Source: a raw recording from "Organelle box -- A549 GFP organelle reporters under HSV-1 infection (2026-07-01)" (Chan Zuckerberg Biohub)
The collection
Live A549 human lung adenocarcinoma cells, each well carrying one GFP-tagged organelle marker, are filmed uninfected or with mCherry-tagged herpes simplex virus 1 (HSV-1) at MOI 3. For this marker there are 16 infected fields (well B3) and 9 uninfected fields (well A3). Fields of one well may overlap and are not independent replicates.
This movie: one infected field, not chosen for what it shows. Top left: GFP-tagged SLC3A2, a plasma membrane marker, as a maximum projection that may not span the whole cell depth. Top right: label-free phase reconstructed from brightfield, one plane. Bottom left: the virus's mCherry, which fills infected cells, one plane. Bottom right: Hoechst (DNA), one plane. Spinning-disk confocal, 0.351 µm per pixel. Seven frames, at 0, 3, 6, 9, 12, 15 and 18 h after virus was added; cells can move, divide or detach unseen between frames. Fluorescence is reduced in size and shown at gamma 0.7 with fixed contrast; the brightest parts can saturate. Bleaching, drift and focus are not corrected.

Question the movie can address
Over 18 h after virus is added, what, if anything, changes in the membrane marker, cell shape, mCherry signal and nuclei, and when, compared with uninfected fields?

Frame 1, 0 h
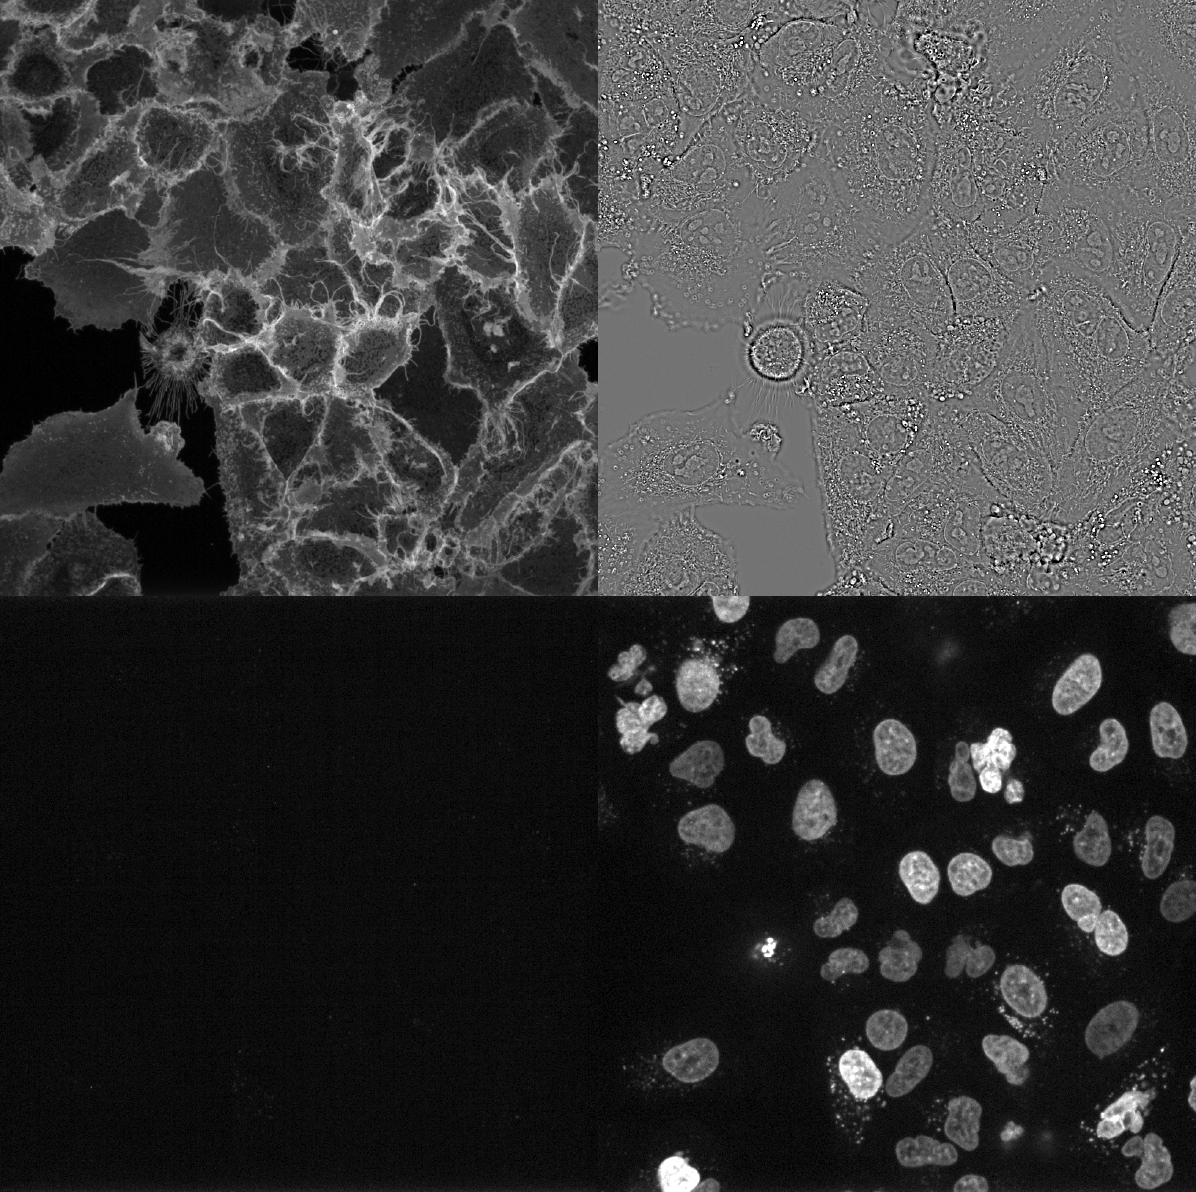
These A549 lung adenocarcinoma cells are at the start of exposure to HSV-1, and the mCherry channel is essentially dark, so no cell yet shows detectable viral reporter expression. In other work, HSV-1 fuses with the host membrane, sends its capsid to a nuclear pore and replicates its DNA in the nucleus, so reporter accumulation should lag behind entry.

SLC3A2 (CD98 heavy chain) carries amino acid transporters such as LAT1 to the cell surface and supports integrin signalling. Here it outlines spread, well-attached cells, strongest along cell contacts and in folds and fine protrusions; overlapping membranes in the projection probably add to that brightness. A few cells hold internal SLC3A2 patches, perhaps endosomal or dorsal folds.

Most nuclei are oval with textured chromatin, and phase shows clear nucleoli. Several are lobed, and some cells carry Hoechst puncta around the nucleus, of uncertain origin. A few very bright nuclei are clusters of lobes that keep their chromatin texture, so they are more likely multilobed or multiple nuclei than condensed dying ones. One rounded cell at the gap in the monolayer, tethered by radial retraction fibres, contains small, bright DNA clumps; it is probably dying, though mitosis is not excluded. Uninfected fields at the same time also hold lobed nuclei, Hoechst puncta and an occasional round cell on such fibres, so none of these features is a sign of virus.

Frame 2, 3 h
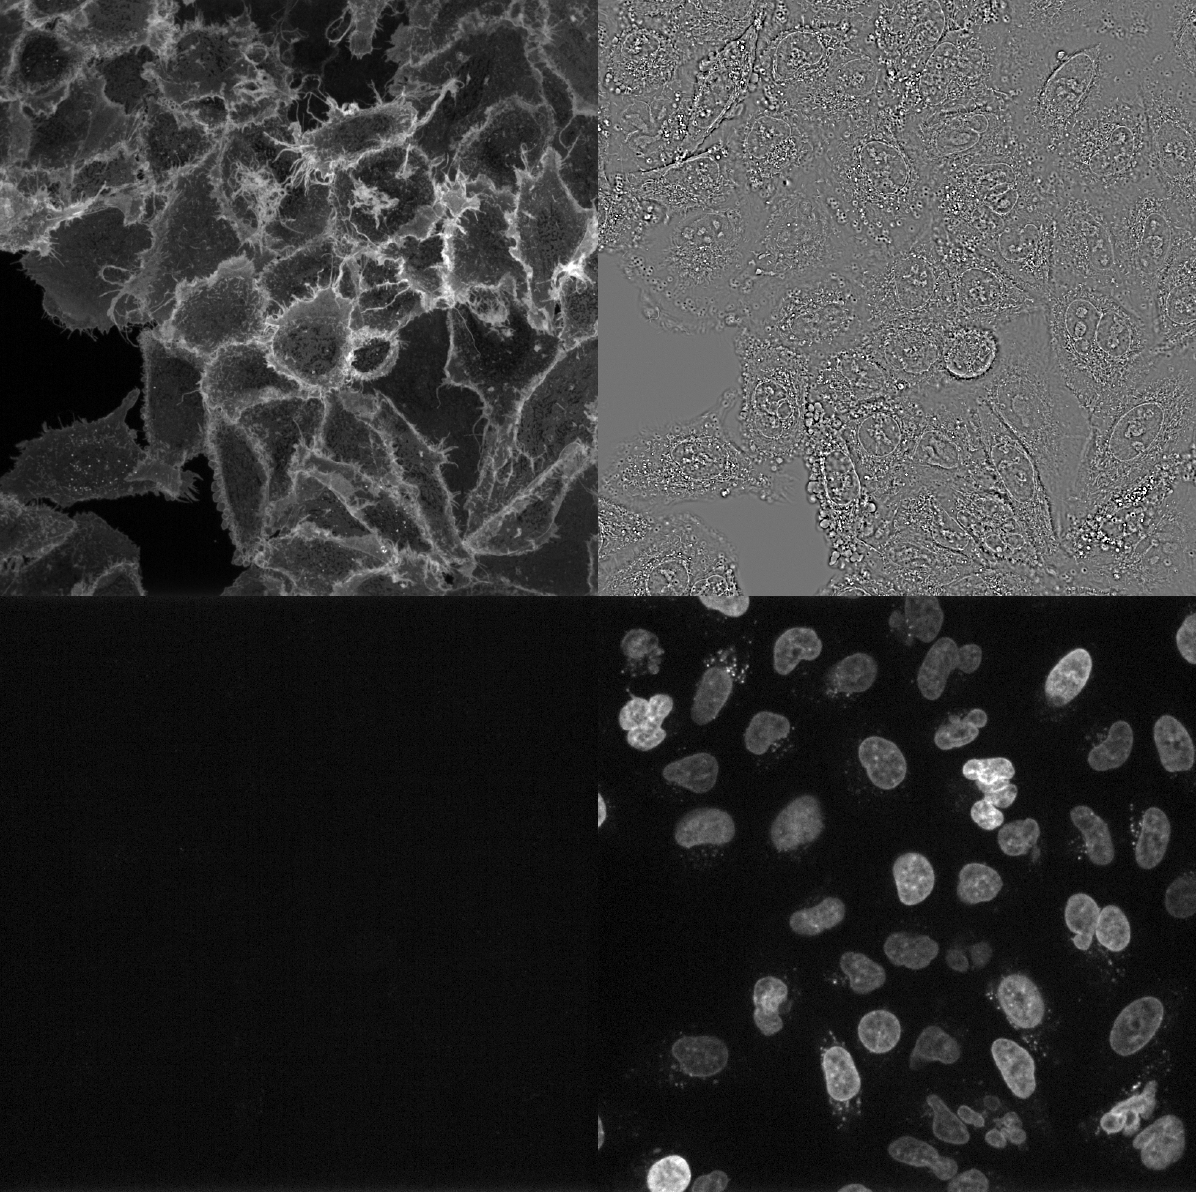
The monolayer is still remodelling as a motile epithelial culture, with almost no readout of viral gene expression. mCherry is dark to the eye in every cell; only one round cell inside the sheet rises barely above background over its whole outline, a possible first trace at the limit of detection. Entry or early gene expression may be under way elsewhere, since in other work HSV-1 reporters often take several hours to become detectable.

Cells beside the gap have shifted into it, and one with a lobed nucleus now occupies the edge near the former rounded cell. That cell and its bright DNA clumps are gone; it may have detached, or less likely respread there. The round cell with the mCherry trace is ringed by SLC3A2, above a faint paired nucleus where a lobed one lay before. It probably rounded in place, lifting its DNA out of the imaged plane.

SLC3A2 stays at the surface with nearly unchanged total signal, and fewer long, curled folds mark central contacts, probably because cells rearranged. Nuclei that can be followed keep their texture but lose about 30% of their Hoechst signal, against 8–20% in uninfected fields. Bleaching or dye loss can explain most of that, and early infection could add to it. Cell cover is still about 90% of the field, so the sheet as a whole has not yet retracted.

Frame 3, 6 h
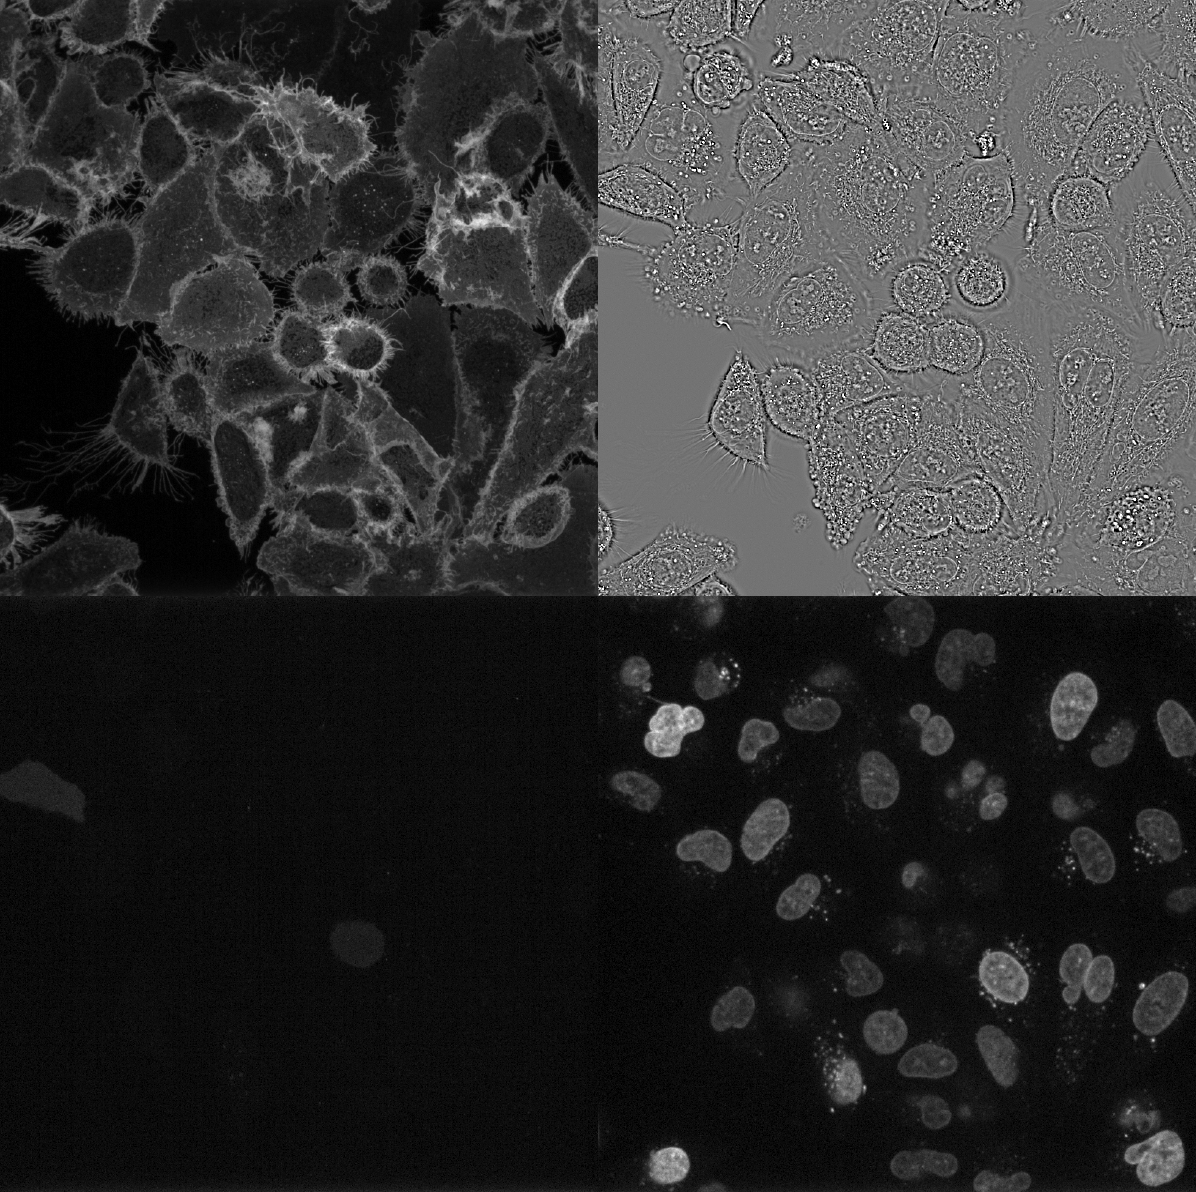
Viral reporter expression has become clearly detectable in two cells, while a wider group is losing its spread shape. Faint mCherry evenly fills a compact cell at the sheet's edge and a round, SLC3A2-ringed cell, probably the one already round at 3 h. Three hours of rounding makes ordinary mitosis less likely for that cell. Its round neighbour lacks visible mCherry, so the pair is probably two adjacent cells rather than new daughters. A few other cells, some of them contracting, carry only a trace at the detection limit.

Two more cells nearby rounded where spread cells lay, their nuclei fading in place, probably as they lifted out of the Hoechst plane. At the gap, another cell pulled back, leaving long SLC3A2-coated retraction fibres, which suggests contraction and loss of adhesion. SLC3A2 remains at the surface with no evident internalisation, but its total signal has dropped by more than a third since 3 h.

Uninfected fields do the opposite over the same interval: their cells spread further into gaps, round cells are rare, and SLC3A2 signal rises. Group retraction and SLC3A2 loss are therefore linked to infection, within the limits of comparing two wells. In other work, HSV-1 lowers transcription of integrin adhesion genes within 8 h [PMC7925104], one possible cause of the weakened attachment. Most retracting cells still lack clear mCherry, so reporter signal may lag behind such effects.

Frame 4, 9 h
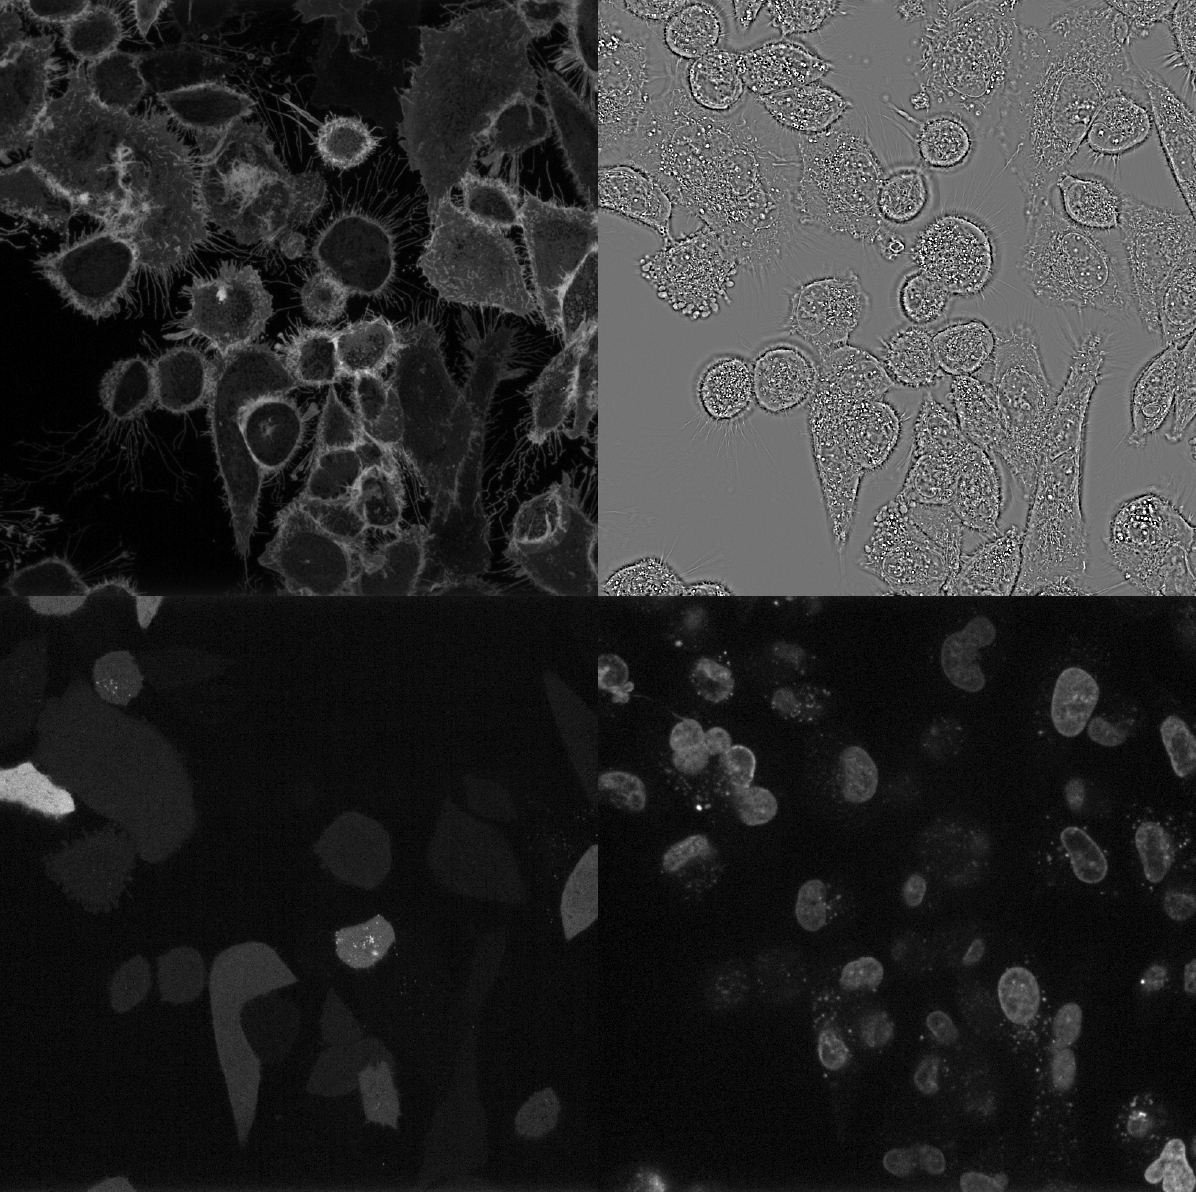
Reporter expression is now detectable in many cells, covering about a quarter of the cell area, while the sheet is contracting apart. The two cells positive at 6 h are now much brighter, the round one with mCherry puncta. Many neighbours fill with weaker, uneven mCherry, probably reflecting differences in viral dose or in timing of gene expression. The pair at the gap, one already retracting at 6 h with at most a trace of reporter, is now round and faintly positive, so its shape change began close to the onset of detectable mCherry or slightly before; some round cells still lack signal.

Cell cover has fallen from about 85% to 72% of the field in 3 h, whereas uninfected sheets keep closing their gaps, so the retraction goes with infection rather than with ordinary culture. SLC3A2 remains on the surface, coating the retraction fibres that span the widening gaps. Its typical brightness over cells is about half that at 0 h, while it holds steady in uninfected cells under the same imaging, so bleaching is an unlikely cause. Rounding beyond the projection and a real loss of the protein both remain possible.

Some nuclei now have clear interiors and chromatin rims, including one in a faintly positive cell; in other work, growing HSV-1 replication compartments displace host chromatin to the nuclear periphery over these hours [PMC6832731]. A large positive cell holds clustered nuclei within one evenly filled outline. Fusion is possible, but a multilobed nucleus was already there.

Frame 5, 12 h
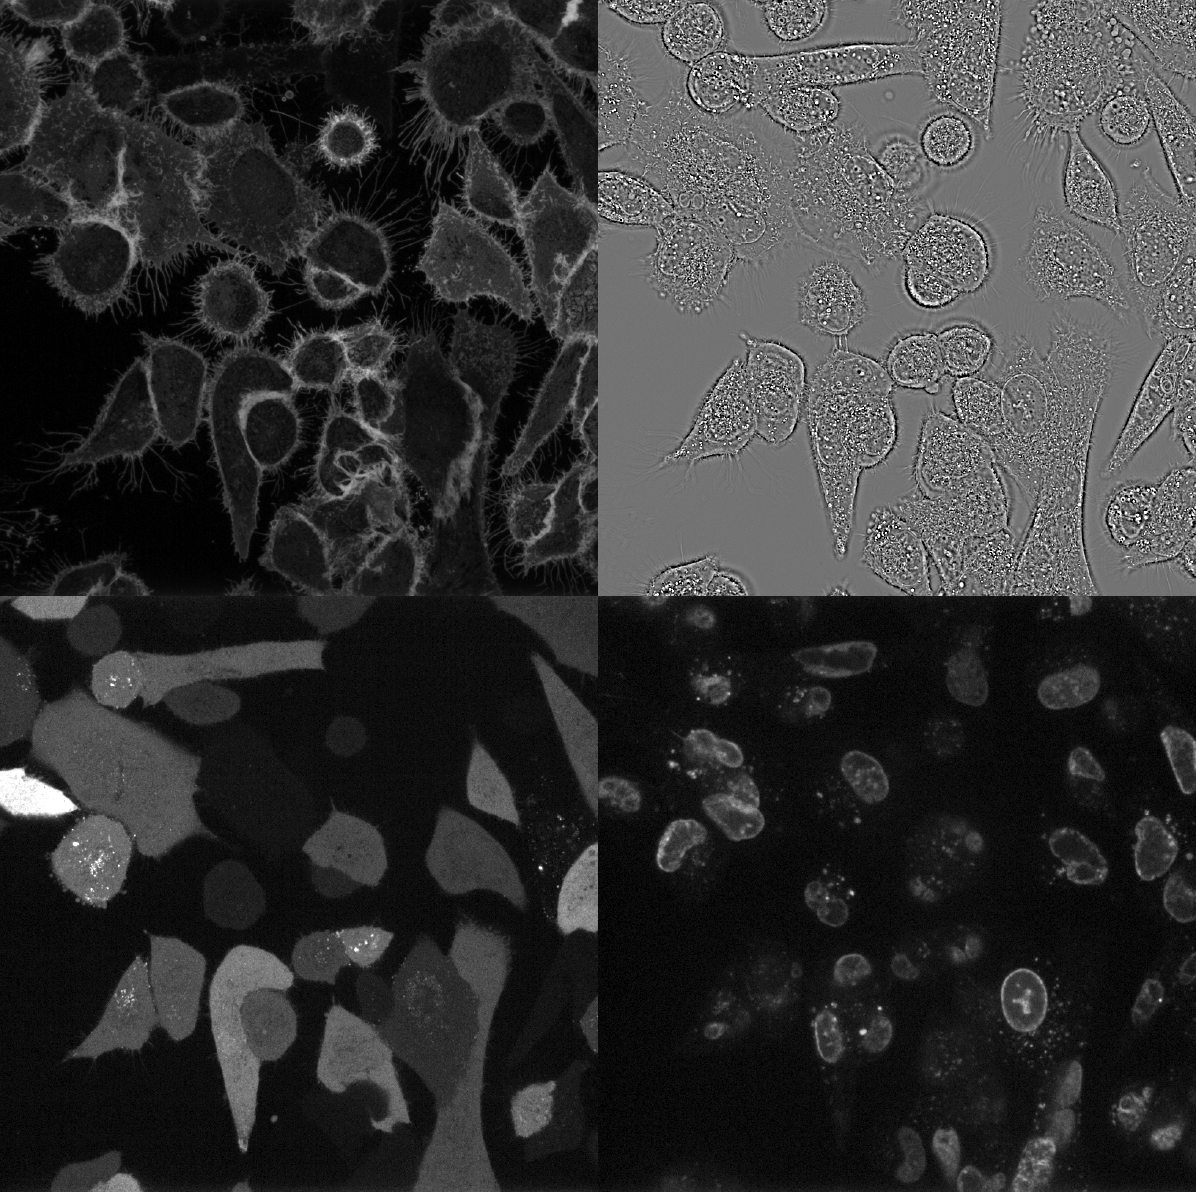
Viral gene expression is accelerating and now includes cells that were dark or barely detectable at 9 h. mCherry rises across most of the field, and coarse puncta appear in more cells, including the pair at the gap and a newly positive spread cell, where they cluster around the nucleus. They could be viral assembly sites or reporter collected in lysosomes; the label alone cannot tell.

That spread cell's nucleus had textured chromatin at 9 h but now has a sharp chromatin rim and a central clump. Rims in several other positive cells also fit replication compartments pushing host chromatin outward.

Shape change is not one-way: the pair at the gap has partly respread while gaining mCherry, so its rounding was reversible rather than terminal detachment. Another cell nearby has rounded with only faint reporter.

SLC3A2 stays at the surface. In the large multinucleate cell, a bright SLC3A2 line matches a short slit lacking mCherry, perhaps a deep fold or a remaining boundary, so fusion remains unproven.

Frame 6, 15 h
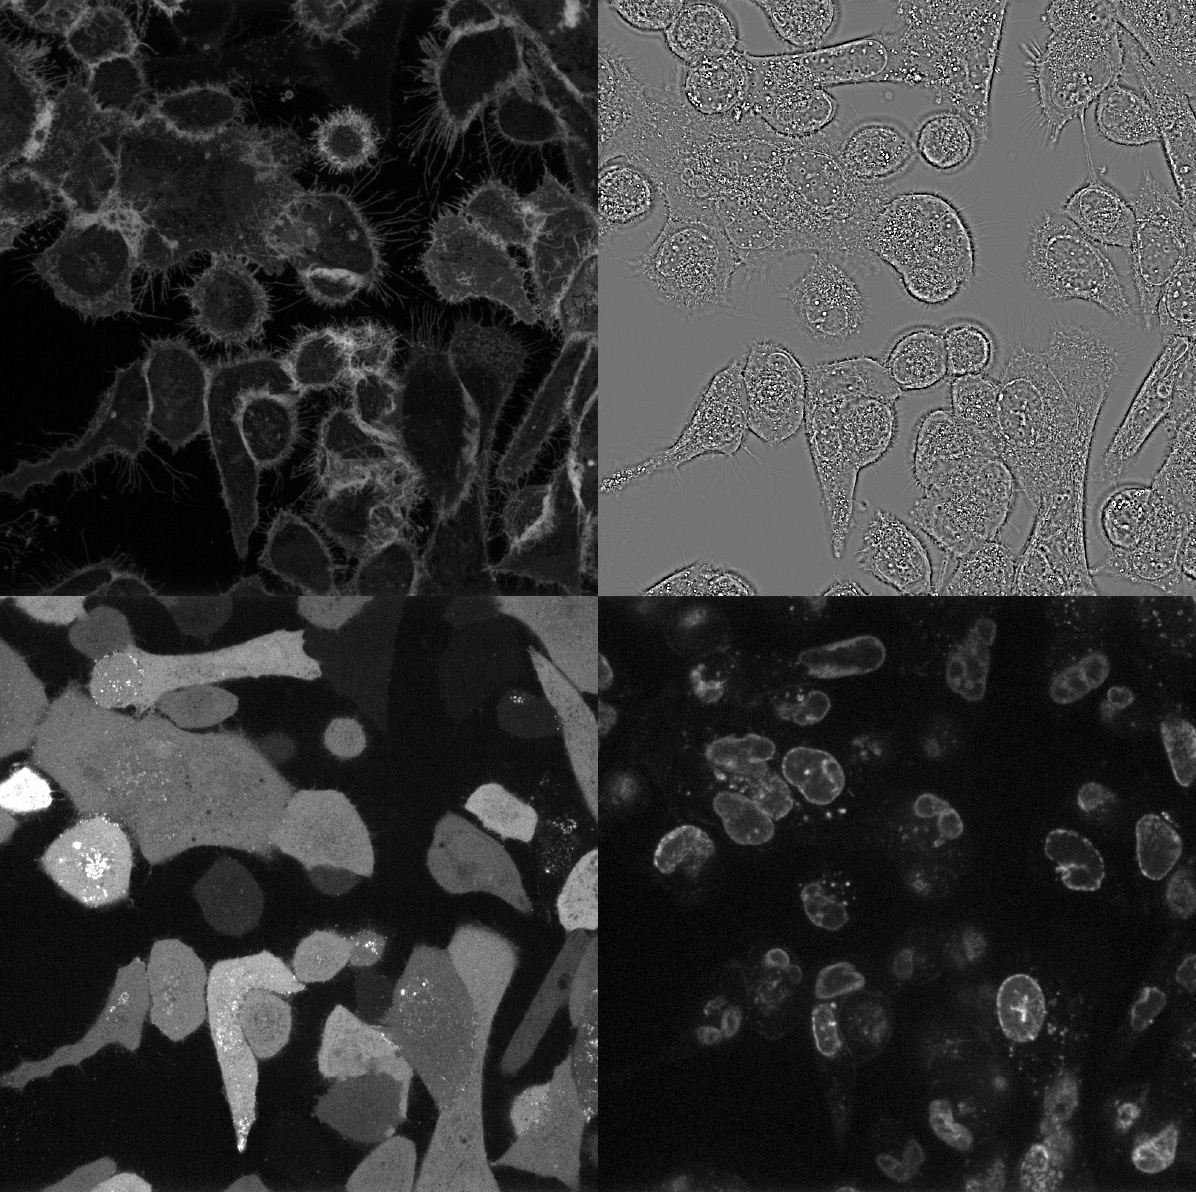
Two neighbouring cells have very probably fused. At 12 h a sharp mCherry border separated the large multinucleate cell from an almost dark spread neighbour. Now even mCherry fills both, no SLC3A2 boundary divides them, and the neighbour's nucleus has moved toward the cluster, enlarged and gained a clearer chromatin rim. Cytoplasmic mixing explains the abrupt match better than the neighbour's own expression happening to catch up. In other work, HSV-1 glycoproteins gB, gD and gH/gL drive such fusion, especially in syncytial strains. The earlier SLC3A2 line and mCherry slit have also gone, so they may have been a remaining boundary, though a transient fold is still possible.

Elsewhere mCherry keeps rising. In one bright cell, puncta have gathered into a star-shaped cluster at the nuclear indentation, perhaps through microtubule transport toward the centrosome. Shape responses still diverge: one positive cell extends a long process, while another compacts, leaving a thin tether. SLC3A2 remains at the surface.

